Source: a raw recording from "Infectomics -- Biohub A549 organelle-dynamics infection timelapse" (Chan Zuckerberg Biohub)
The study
Live A549 human lung adenocarcinoma cells carrying fluorescent reporters are imaged in 3D over time on Mantis, a combined label-free and light-sheet microscope, with or without flavivirus. With this marker there are 16 Zika fields (MOI 5, well B4) and 4 uninfected fields (well A4).

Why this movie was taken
It is one Zika field from a systematic collection on organelle dynamics during infection, not chosen for what it shows. Left: fluorescence, green = G3BP1 (cytosolic; gathers in stress granules), magenta = pAL17, a viral infection reporter. From general knowledge, not the record, such sensors are anchored in the endoplasmic reticulum and move into the nucleus once cut by the viral protease. Right: label-free phase of the same field, one plane. 67 frames, 30 min apart, 3 to 36 h after infection (taking the archive's 'hours post perturbation' as the first frame); 0.227 µm per pixel. Fluorescence is a projection that may not span the cells' whole depth, at gamma 0.7 with fixed contrast; the brightest parts can saturate. Bleaching, drift and focus are uncorrected. Fields of one well may overlap, so they are not independent replicates.

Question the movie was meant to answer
Do the distributions of G3BP1 and the infection reporter, and the cells' appearance, change over time after Zika virus is added, and if so when and in which cells?

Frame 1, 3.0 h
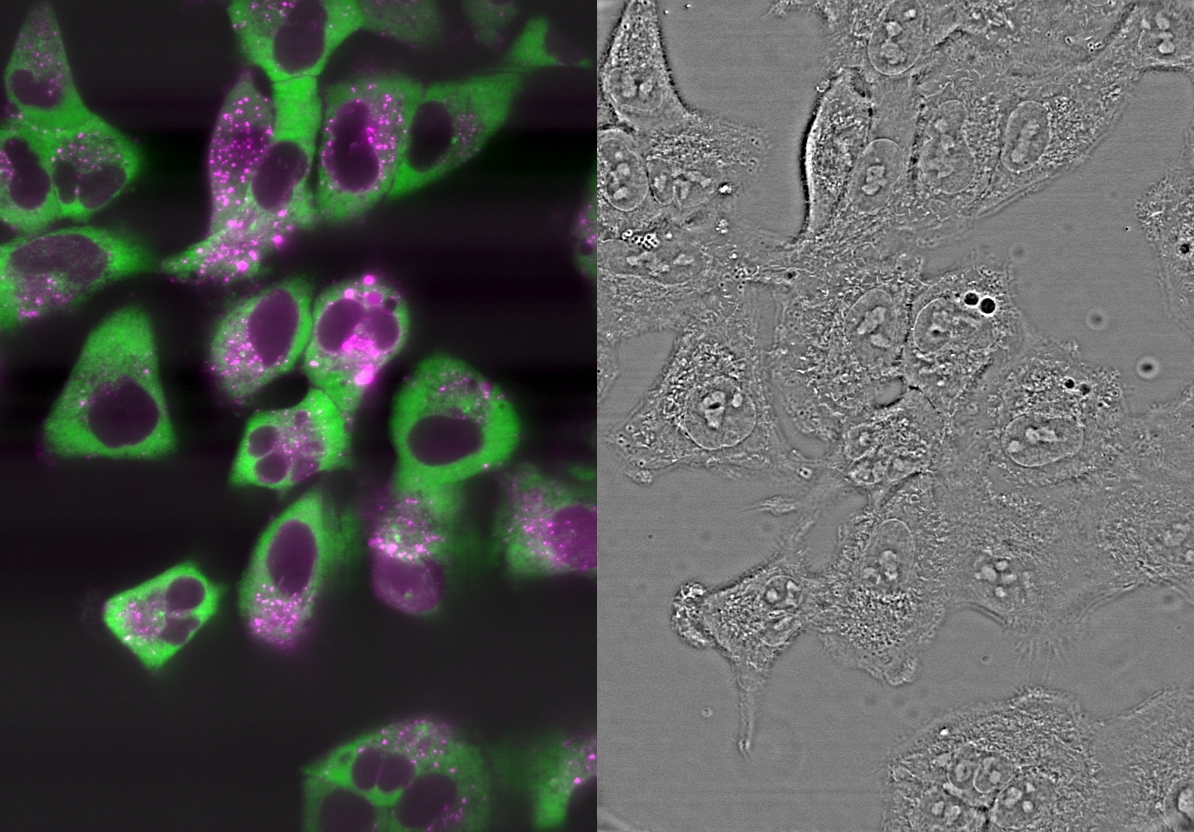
These A549 lung carcinoma cells are at an early stage of possible Zika infection, when entering virus would be uncoating and translating its RNA genome into a polyprotein on the ER. In cells generally, the viral protease NS2B-NS3 helps cut that polyprotein. If pAL17 works like similar sensors, the same protease would free it from the ER to enter the nucleus. G3BP1 tests a second response: when translation initiation stalls, it condenses with untranslated mRNA into stress granules, although flaviviruses often suppress this.

At 3 h, G3BP1 is spread through the cytosol and largely excluded from nuclei, with no clear stress granules, so there is no sign of a widespread stress response. pAL17 sits mostly in cytoplasmic puncta, often clustered beside the nucleus. These are probably lysosomes or reporter aggregates rather than viral structures, and one cell carries much larger bodies. Most nuclei are dim, but two, in neighbouring cells, hold somewhat more pAL17. That could be baseline variation or out-of-focus signal, and seems early for substantial protease activity.

The cells are mostly spread and attached, with distinct nucleoli in phase. Several contain multiple or lobed nuclei, and some contain dense droplets, probably lipid. This variation already exists, so each cell must be compared with its own starting state.

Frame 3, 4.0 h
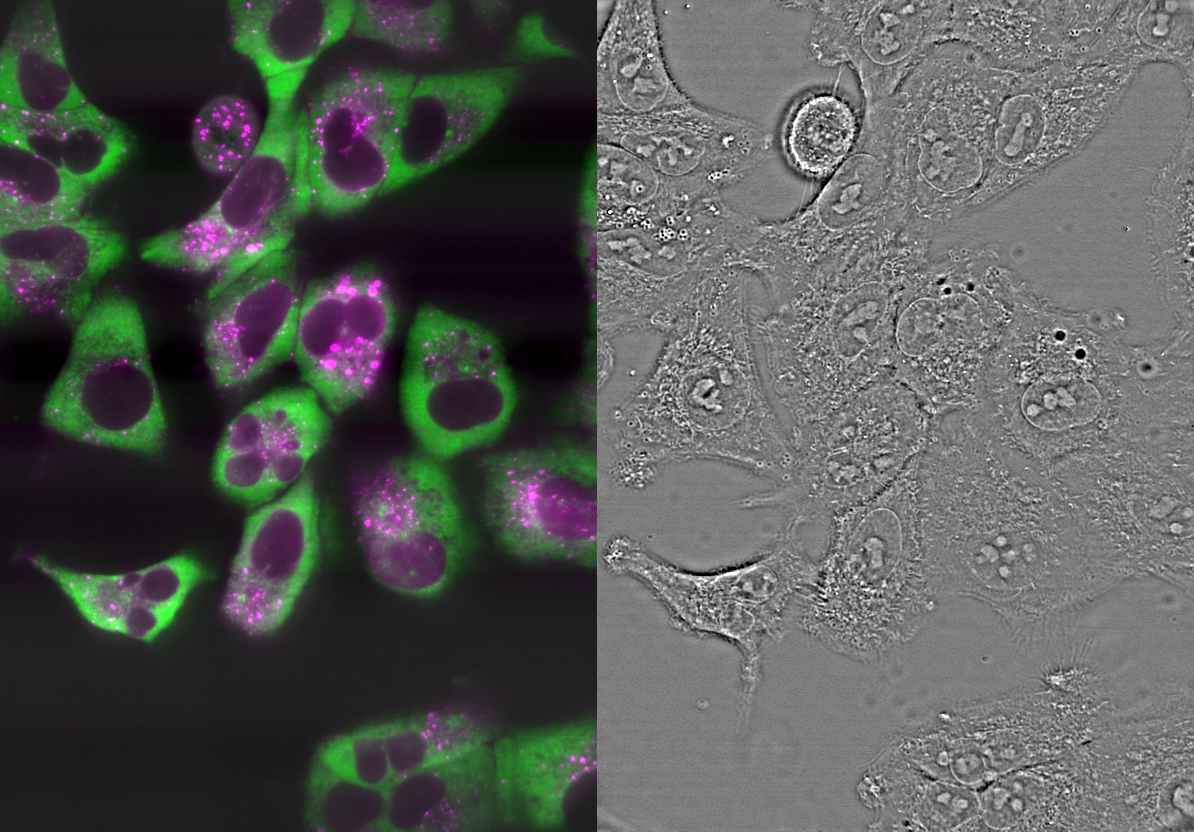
One cell is rounding up, probably to enter mitosis, while its neighbours show no clear infection response. The elongated cell near the top, rich in pAL17 puncta and poor in G3BP1, is still spindle-shaped at 3.5 h but is a smooth sphere by 4 h, with thin strands still linking it to its surroundings. These look like the retraction fibres of a mitotic cell, which loosens its adhesions and stiffens its cortex. There is no blebbing or fragmentation to suggest apoptosis, but only division or re-spreading would settle it.

Elsewhere G3BP1 stays diffuse. A few tiny foci beside nuclei were already present at 3 h, so they are not evidence of a new stress response. pAL17 bodies shift around, as mobile vesicles or aggregates would. The same two neighbouring nuclei keep their higher pAL17, and one is now sharply outlined, which makes stray signal less likely. With no clear rise, this still fits baseline variation better than new protease activity.

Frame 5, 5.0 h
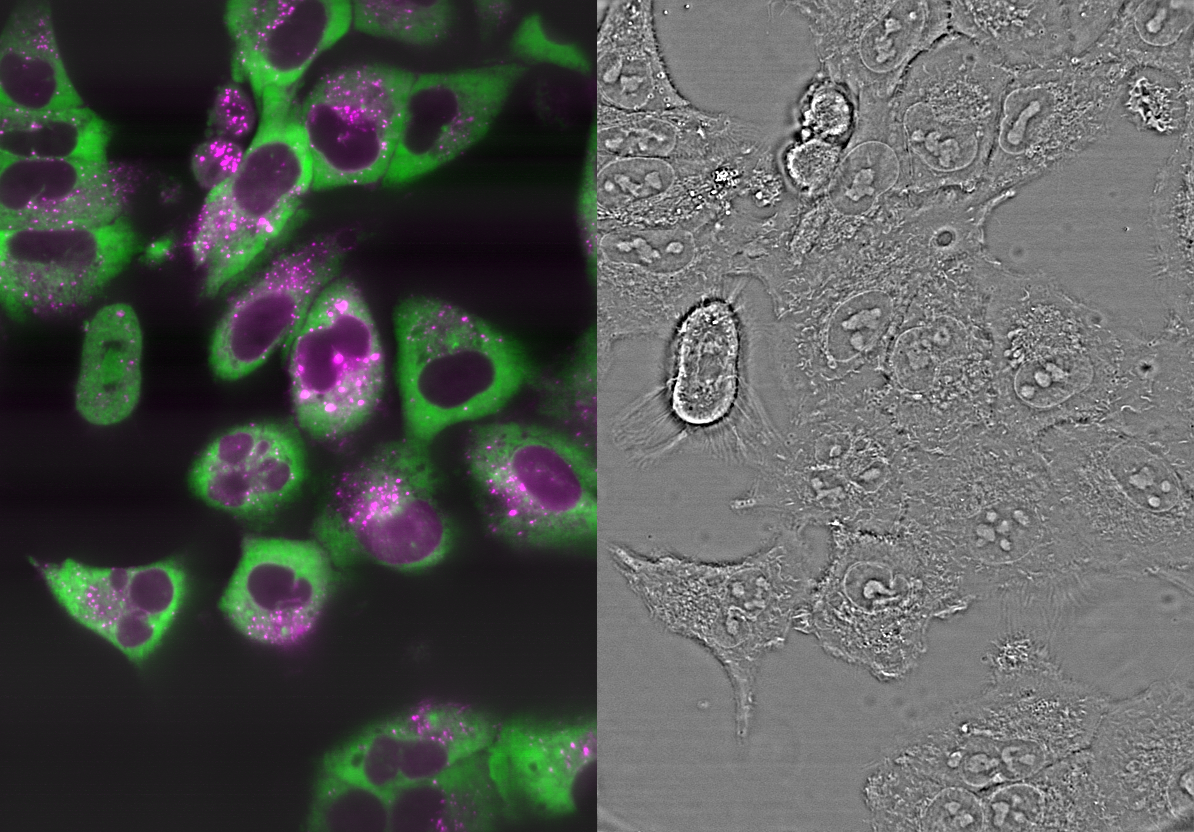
Two cells are now dividing, so entry into a Zika-treated culture has not stopped the cell cycle in these cells. The cell that rounded up earlier stayed a sphere at 4.5 h. By 5 h it is two similar bodies side by side, each carrying pAL17 puncta, which strongly favours mitosis over death. Their knobbly surfaces probably reflect cortical blebbing around cytokinesis, but re-spreading would confirm it.

The large triangular cell at the left goes through division faster. By 4.5 h its sharp nuclear outline and nucleoli have gone while it is still spread, so its nuclear envelope has probably broken down. By 5 h it is an elongated capsule held by retraction fibres, with G3BP1 excluded from two parallel bars, most likely chromosome sets separating in anaphase. G3BP1 fills the space between them because no envelope keeps it out.

Elsewhere G3BP1 remains diffuse, and the two pAL17-richer nuclei show no clear rise, so infection remains undetected.

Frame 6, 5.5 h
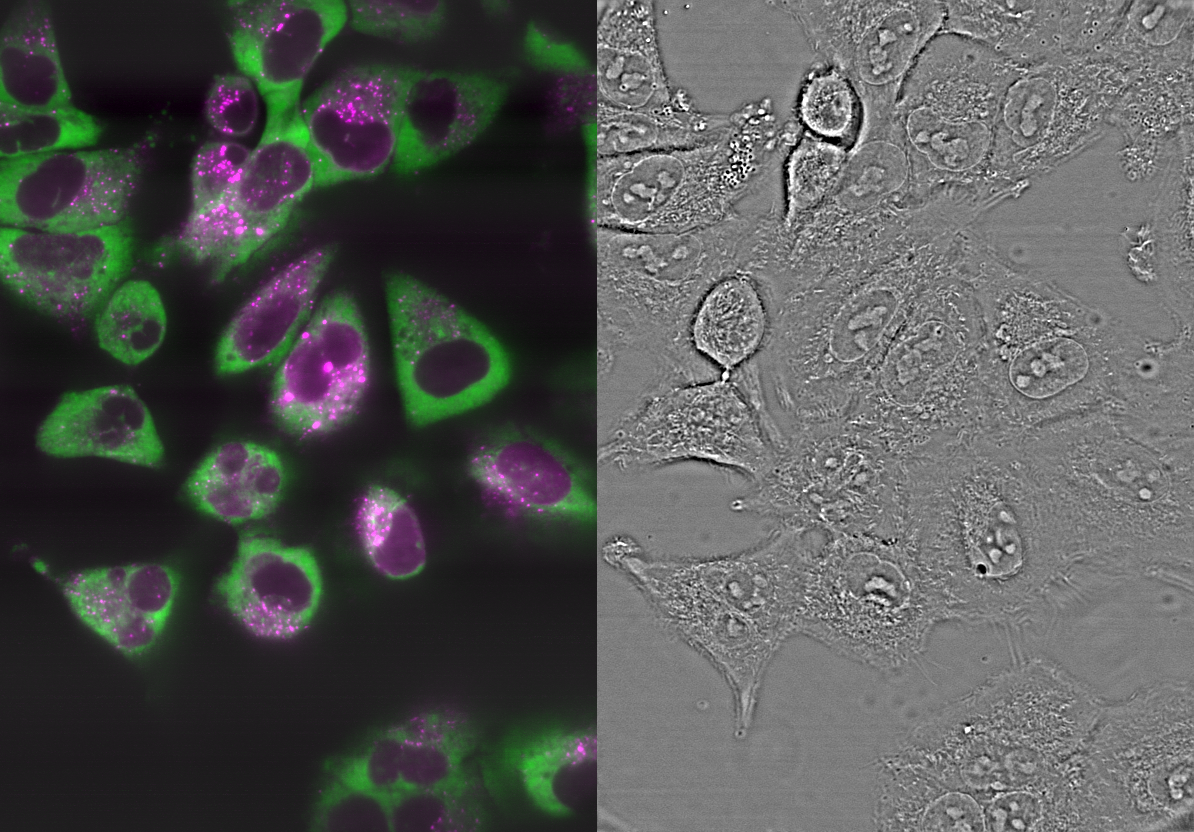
Both divisions are now finishing, which confirms that the triangular cell was in anaphase at 5 h. Its two daughters have separated but stay joined by a thin bridge with a bright dot in phase, probably the midbody awaiting final cutting. G3BP1 is again kept out of compact, lobed areas in each daughter, as expected when nuclear envelopes reform around chromosomes. The lower daughter is already flattening while its sister remains round. The earlier pair also show clear nuclei and smoother surfaces, and one is beginning to spread, supporting mitosis over death.

One of the two cells with a pAL17-richer nucleus has contracted abruptly. Its broad cytoplasm has drawn in and its nucleus is narrower, but the nucleoli persist and G3BP1 stays outside. The contraction crowds its cytoplasmic pAL17 puncta together beside the nucleus, while the nuclear signal is no higher than at 5 h, so nothing here points to protease cleavage. Early stress, detachment or preparation for mitosis could explain the collapse. G3BP1 shows no clear stress granules elsewhere, so infection remains unproven.

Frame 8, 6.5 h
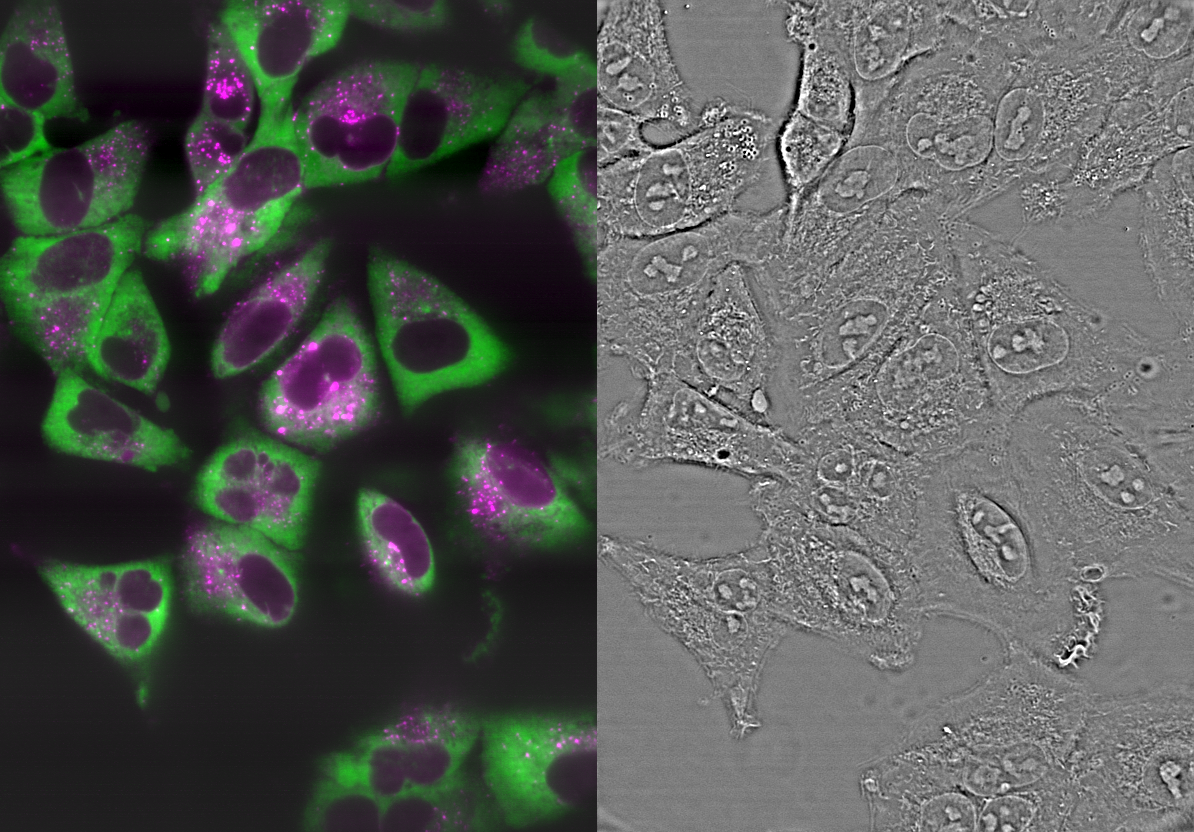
Both divisions have now given rise to re-spreading daughters, so these cells complete mitosis and re-enter interphase within about an hour or two. The triangular cell's daughters have flattened, and each now excludes G3BP1 from a larger, smoother nucleus with visible nucleoli, as expected when chromatin decondenses and nuclear import resumes. A small rounded body that contains G3BP1 lies between them, probably a cytoplasmic remnant near the former bridge. The upper pair elongates more slowly and stays thick and in contact, each daughter keeping inherited pAL17 puncta.

The contracted cell has not rounded up for mitosis or fragmented. It becomes lens-shaped, its nucleus narrows further, and puncta gather along one side, while G3BP1 stays diffuse around it. Altered adhesion or cell tension now seems likelier than early death. Its nuclear pAL17 looks lower, not higher, as does its neighbour's, although a change in sampled depth could contribute. That weakens the case for protease cleavage, and stress granules remain absent.

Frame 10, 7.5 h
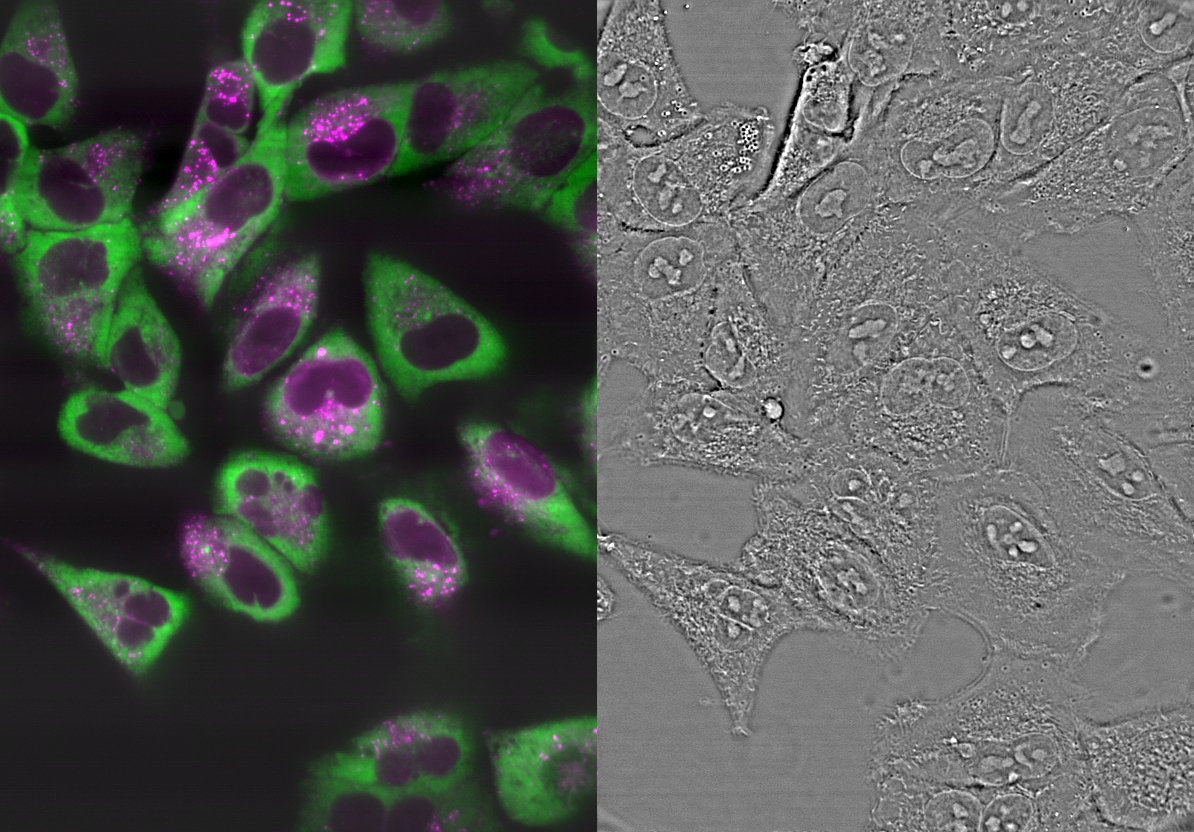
The contracted cell is recovering, so its collapse was reversible and not the start of death. Its nucleus broadens by 7 h and its cytoplasm is flat and widely spread again by 7.5 h, with pAL17 puncta gathered at one end and G3BP1 still diffuse. This supports a temporary change in adhesion or actomyosin tension, though the trigger is unknown.

Another cell, at the lower right edge of the field, is probably entering mitosis. Its nucleus and nucleoli were distinct through 7 h, but by 7.5 h the nuclear outline is gone and G3BP1 reaches into the former nuclear area, as expected when the envelope breaks down. Rounding or chromosome separation should follow if so. The slower daughter pair is still elongating, with a ruffled or blebbing end on the upper cell.

The neighbour's pAL17-richer nucleus looks slightly brighter again, but within its earlier fluctuation. With no nuclear rise across the field and only isolated, persistent G3BP1 specks, neither protease activity nor a stress-granule response is evident.

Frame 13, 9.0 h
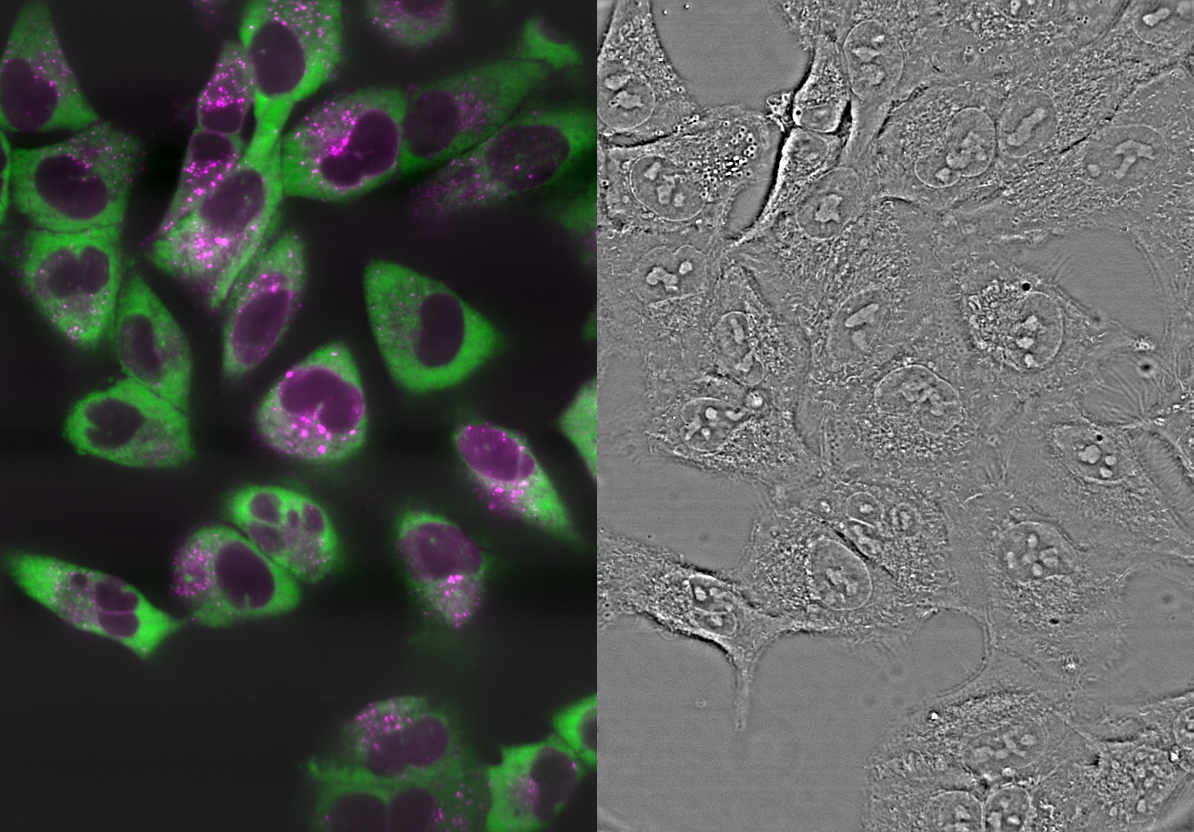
The edge cell suspected of entering mitosis has divided, so dividing in this Zika-treated culture is still possible at 8 to 9 h. It rounds up by 8 h, held by retraction fibres, with G3BP1 throughout its interior. By 8.5 h it is smaller and irregular, with a second G3BP1-containing body at the edge of the field. By 9 h the visible daughter is spreading and excludes G3BP1 from a nucleus again. Chromosome separation fell between frames or out of view.

Another cell at the right border is drawing inward, leaving a fan of fine fibres, probably adhesions retained as it contracts. Mitosis is possible, but most of the cell is out of view. Beside it, the narrow cell with pAL17 in its nucleus also compacts, so its slightly stronger nuclear signal need not mean cleavage.

The slow daughter pair remains thick hours after dividing. Elsewhere nuclear pAL17 shows no sustained rise, and G3BP1 stays diffuse apart from a persistent juxtanuclear focus, so neither infection nor a stress-granule response is evident.

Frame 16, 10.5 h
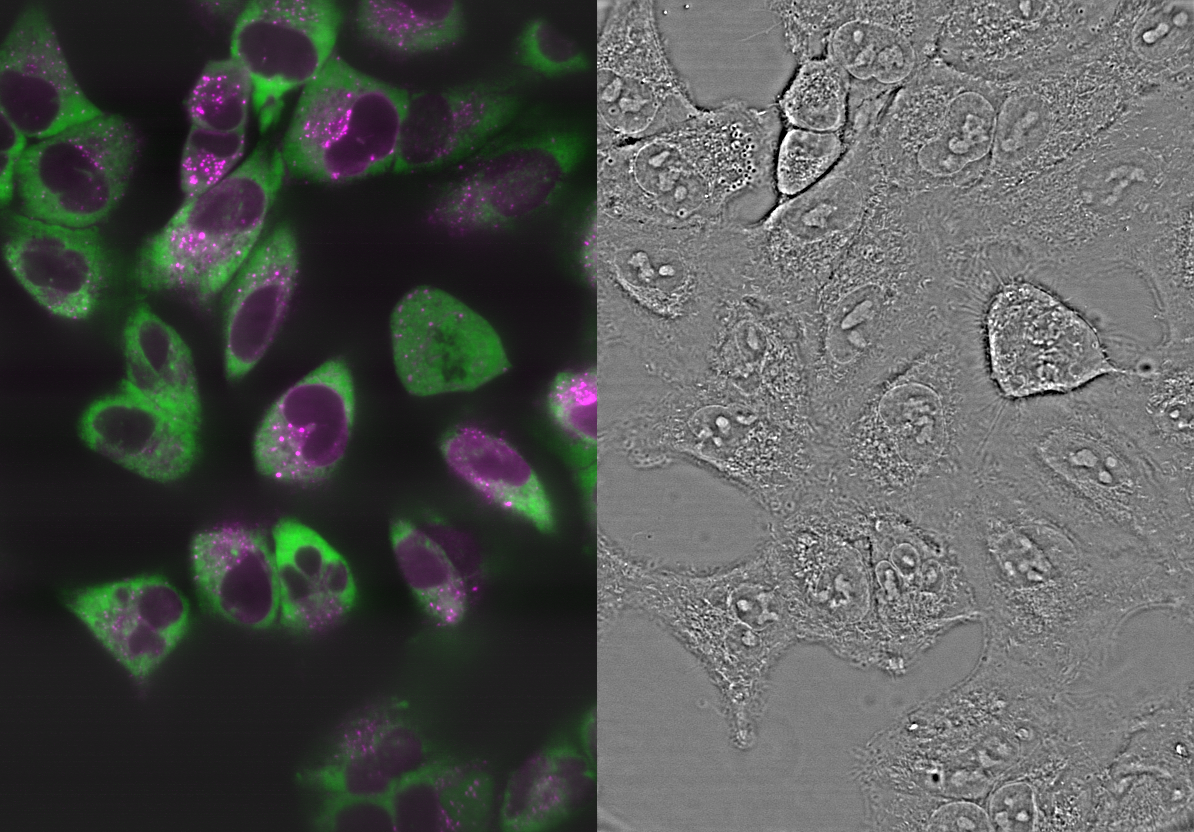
Another cell has entered mitosis, so this culture still contains cycling cells at 10.5 h. The G3BP1-rich cell right of the field's centre kept a clear nucleus through 10 h. By 10.5 h it has rounded partly, bristles with retraction fibres, and G3BP1 fills the former nucleus. Only an irregular central patch excludes it, most likely condensed chromosomes in prometaphase or metaphase. Envelope breakdown therefore took place within one 30-minute interval.

The slow daughter pair has become more compact instead of spreading. Both keep nuclei, so this is probably weak adhesion rather than a second mitosis. The elongated multinucleate cell at the lower left broadens and advances, trailing a tail.

A pAL17-bright cell enters at the right border from 10 h. Its strongest signal appears to lie beside the nucleus, and its history is unknown. The pAL17-richer nucleus nearby shows no sustained rise, and G3BP1 forms no clear stress granules, so infection remains undetected.

